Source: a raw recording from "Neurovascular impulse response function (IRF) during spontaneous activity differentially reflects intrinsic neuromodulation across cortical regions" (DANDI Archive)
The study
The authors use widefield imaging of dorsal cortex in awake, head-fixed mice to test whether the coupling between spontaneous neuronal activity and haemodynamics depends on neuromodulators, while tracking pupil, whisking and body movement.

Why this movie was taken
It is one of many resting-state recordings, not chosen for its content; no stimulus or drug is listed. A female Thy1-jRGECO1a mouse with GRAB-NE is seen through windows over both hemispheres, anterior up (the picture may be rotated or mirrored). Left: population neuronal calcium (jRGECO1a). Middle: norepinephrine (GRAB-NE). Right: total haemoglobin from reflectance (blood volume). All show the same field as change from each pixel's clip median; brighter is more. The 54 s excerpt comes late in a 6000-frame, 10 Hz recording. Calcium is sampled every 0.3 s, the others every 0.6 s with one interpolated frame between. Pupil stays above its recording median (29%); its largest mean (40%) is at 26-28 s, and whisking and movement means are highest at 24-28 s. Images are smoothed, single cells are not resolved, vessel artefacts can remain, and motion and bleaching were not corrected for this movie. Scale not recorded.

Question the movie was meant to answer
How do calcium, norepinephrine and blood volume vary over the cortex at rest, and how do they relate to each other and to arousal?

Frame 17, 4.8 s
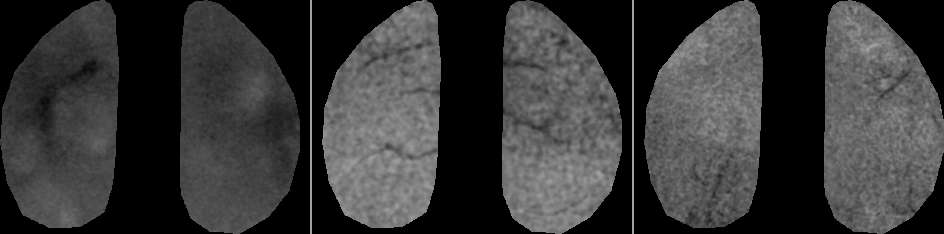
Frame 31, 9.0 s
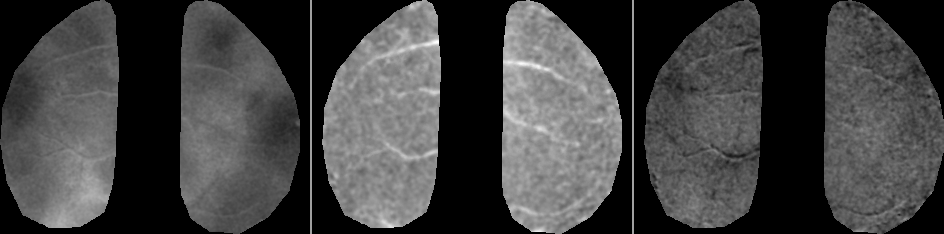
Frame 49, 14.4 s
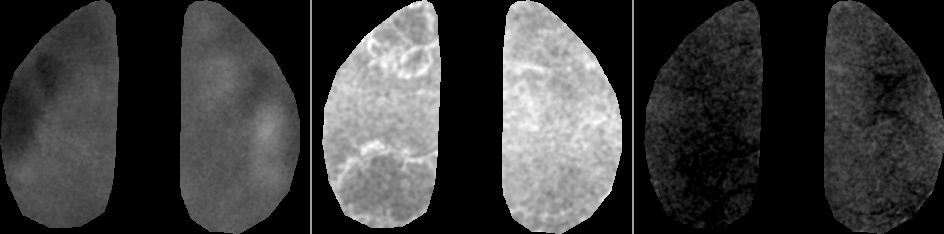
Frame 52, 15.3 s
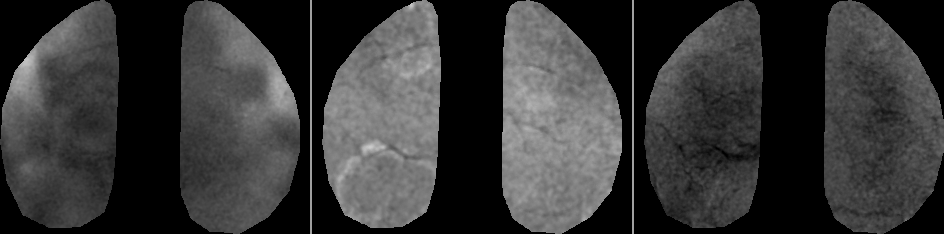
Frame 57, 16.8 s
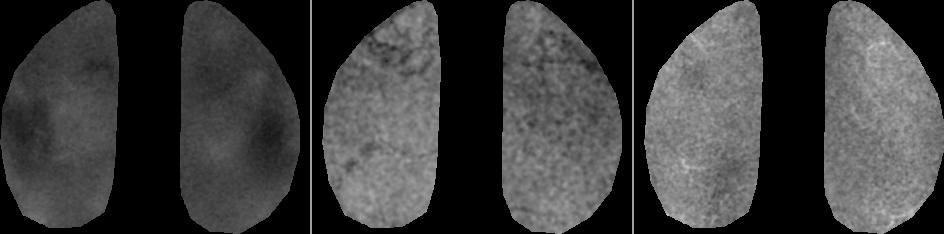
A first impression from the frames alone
One-sided lateral calcium bursts tend to fall on high-norepinephrine, low-blood moments. Seen: compact lateral calcium foci on one side appear at 3.0, 12.3, 19.8 and 52.2 s (left), 14.4 s (right) and 45.9 s (left posterolateral). In each of these frames the norepinephrine map is moderately to very bright and haemoglobin is low. At 3.0, 12.3 and 19.8 s the left lateral focus is accompanied by a small anterior-medial focus in the same hemisphere. Strong mirrored anterolateral activity at 15.3, 32.4, 41.7 and 43.2 s occurs with middling or low norepinephrine. Established: barrel cortex and whisker motor cortex are strongly connected within a hemisphere. Inference: phasic arousal may favour focal sensorimotor events within one hemisphere over callosally shared ones, or one-sided whisker or face movements may accompany brief locus coeruleus bursts. Exceptions exist: the one-sided burst near 4.2 s comes as norepinephrine falls, and the large left lateral burst at 33.9 s has low norepinephrine. The notes treat one-sidedness and norepinephrine phase separately.

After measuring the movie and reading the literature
One-sided bursts: no steady tie to norepinephrine
Brief one-sided patches of activity in the mouse cortex are real, but when all were counted by a fixed rule in four short movies (79 one-sided, 207 mirrored) they were no more tied to high norepinephrine than two-sided patches; a link to low blood volume appears only for the strongest patches, mainly in two of the movies.

Could not be run: the full recordings, more mice, side-resolved whisker video, and asymmetry with the mutant sensor. What follows covers four 54 s clips from two mice.

The lateral cortex flickers with compact calcium patches, some on one side only; 7 of 15 stay above half-maximum for just one 0.3 s sample. The reader's six foci are visible, though only three of six are strictly one-sided. Norepinephrine (NE) is clearly high in five of the six and blood volume low in all six. The anterior-medial companion is clear in one of three frames and belongs to a network that is present outside the events and in both hemispheres.

Counting every event removes the NE link. In this movie 2 of 15 strictly one-sided events fall in the top NE third; across four movies 25 of 79 do, with mean percentile 0.50 against 0.51 for 207 mirrored events. Clear one-sided patches occur at low NE, for example at 36.9 s. Asymmetry corrected for amplitude is unrelated to NE in all four movies. A strong effect would have been seen in this clip (81% power), a weak one probably not.

Several results go the other way. Restricting this movie to measured NE frames and a loose definition gives 0.70 against 0.43 (15 and 17 events), but interpolated frames lean the opposite way, the strict rule gives nothing, and three other movies do not repeat it. A small barrel-like box favours higher NE, unstably. Raw asymmetry amplitude follows NE weakly in three movies, mostly through overall activity. The strongest one-sided events do have lower blood volume (0.35 against 0.49, 43 and 122 events, p=0.009 uncorrected), but this rests largely on two movies and disappears without them. The blood half of the claim is therefore unsettled, not refuted.

Excerpting could have made the pattern. NE is above median in 79% of frames before 29 s and 6% at 34-49 s, NE and haemoglobin oppose each other in every movie, and the stills show only some frames. The opposition fits the vasoconstriction in the source abstract; some optical crosstalk is possible, since one mutant-sensor movie shows a smaller inverse slope.

The nearest published result is reduced interhemispheric barrel correlation during whisking (PMC8253780). An NE link to single one-sided bursts would be new, but it is not shown here. Cause was never tested: callosal, whisker and locus coeruleus mechanisms remain inference. The source paper could not be read. I judge the NE claim most likely a product of frame selection.

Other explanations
1) NE favours within-hemisphere over callosal activity (mechanism untested): against, 25 of 79 events at chance and homotopic spatial correlation not falling with NE (r 0.11, 0.16, 0.19, -0.05); for, the barrel box and measured-frame subset. About 8%.
2) One-sided whisks drive both: in main NE follows whisking (r=0.47, 2 s bins) but normalised asymmetry does not (0.08; |r|<=0.15 in all four). Elsewhere whisk-NE is 0.17, -0.20, -0.44, and raw asymmetry falls with whisking (-0.58, -0.76, -0.32; main -0.06), the opposite of the prediction, perhaps through amplitude. Side not recorded. About 5%.
3) The strongest one-sided events favour low blood volume without any NE tie: rests on two of four movies, post hoc; residual haemoglobin correction error is not excluded. About 10%.
4) Crosstalk or motion makes the foci: asymmetry vs vessel-edge motion proxy -0.02, -0.11, 0.01, -0.15 (p=0.06 for the last); foci are compact and by eye do not follow vessels, though vessel outlines at 19.8 s suggest some motion. Under 3% for the foci. Crosstalk may feed the NE/HbT opposition: the one mutant-sensor movie shows a smaller inverse slope (-0.10 vs -0.47 to -0.92 %/uM; r=-0.19).

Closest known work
PMC8253780 (opened), the nearest: interhemispheric barrel-cortex correlation falls during whisking (12.2% for spikes) with lower callosal activity; neuromodulation not excluded. Same: symmetry of barrel areas depends on active state. Differs: electrodes and patch clamp, no NE sensor, no focal one-sided bursts. Left as new would be an NE link to single one-sided bursts, which these movies do not show.
PMC10592480 (opened): widefield jRGECO1a plus haemodynamics; resting activity tends to be bilaterally symmetric, and regional symmetry differs between rest and locomotion. No NE.
PMC10238096 (opened): noradrenergic axons, whisking and pupil; one hemisphere at a time.
PMC8682997 (opened): noradrenergic axons and vigilance; matched passages were Methods only.
PMC10089924 (abstract only): NE, astrocytes and bihemispheric synchrony.

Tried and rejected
Left-right block difference vs NE: max |L-R| r=0.01, p=0.98 over all frames; on measured NE frames 0.10, detrended 0.19 (p=0.05), and 0.20 (p=0.01) in rec_16137907. Right-over-left difference vs NE -0.28, p=0.05. Raw asymmetry amplitude, detrended: main 0.30 (p=0.01, measured frames) or 0.24 (p=0.04, all), 0.06 without the 23-29 s burst, 0.07 with activity regressed out; rec_16137905 0.17 (p=0.05; 0.00 regressed); rec_16137907 0.21 (p<0.01), still 0.16 (p=0.04) without its burst, 0.11 (p=0.13) regressed; rec_16137783 0.03. Raw asymmetry vs HbT: -0.21, -0.33, -0.29 in the other three (p<=0.03) but 0.19 in main; normalised 0.08, 0.19 (p=0.06), -0.08 and -0.04. Lags +/-1.8 s: |r|<=0.19. PROCESSING: calcium is every 3rd frame of 10 Hz, NE/HbT every 6th with one interpolated, clip medians subtracted; 7 of 15 one-sided events exceed half-maximum in only one sampled frame, so events and sub-second NE pulses are undersampled and the 54 s excerpt carries a slow NE trend.

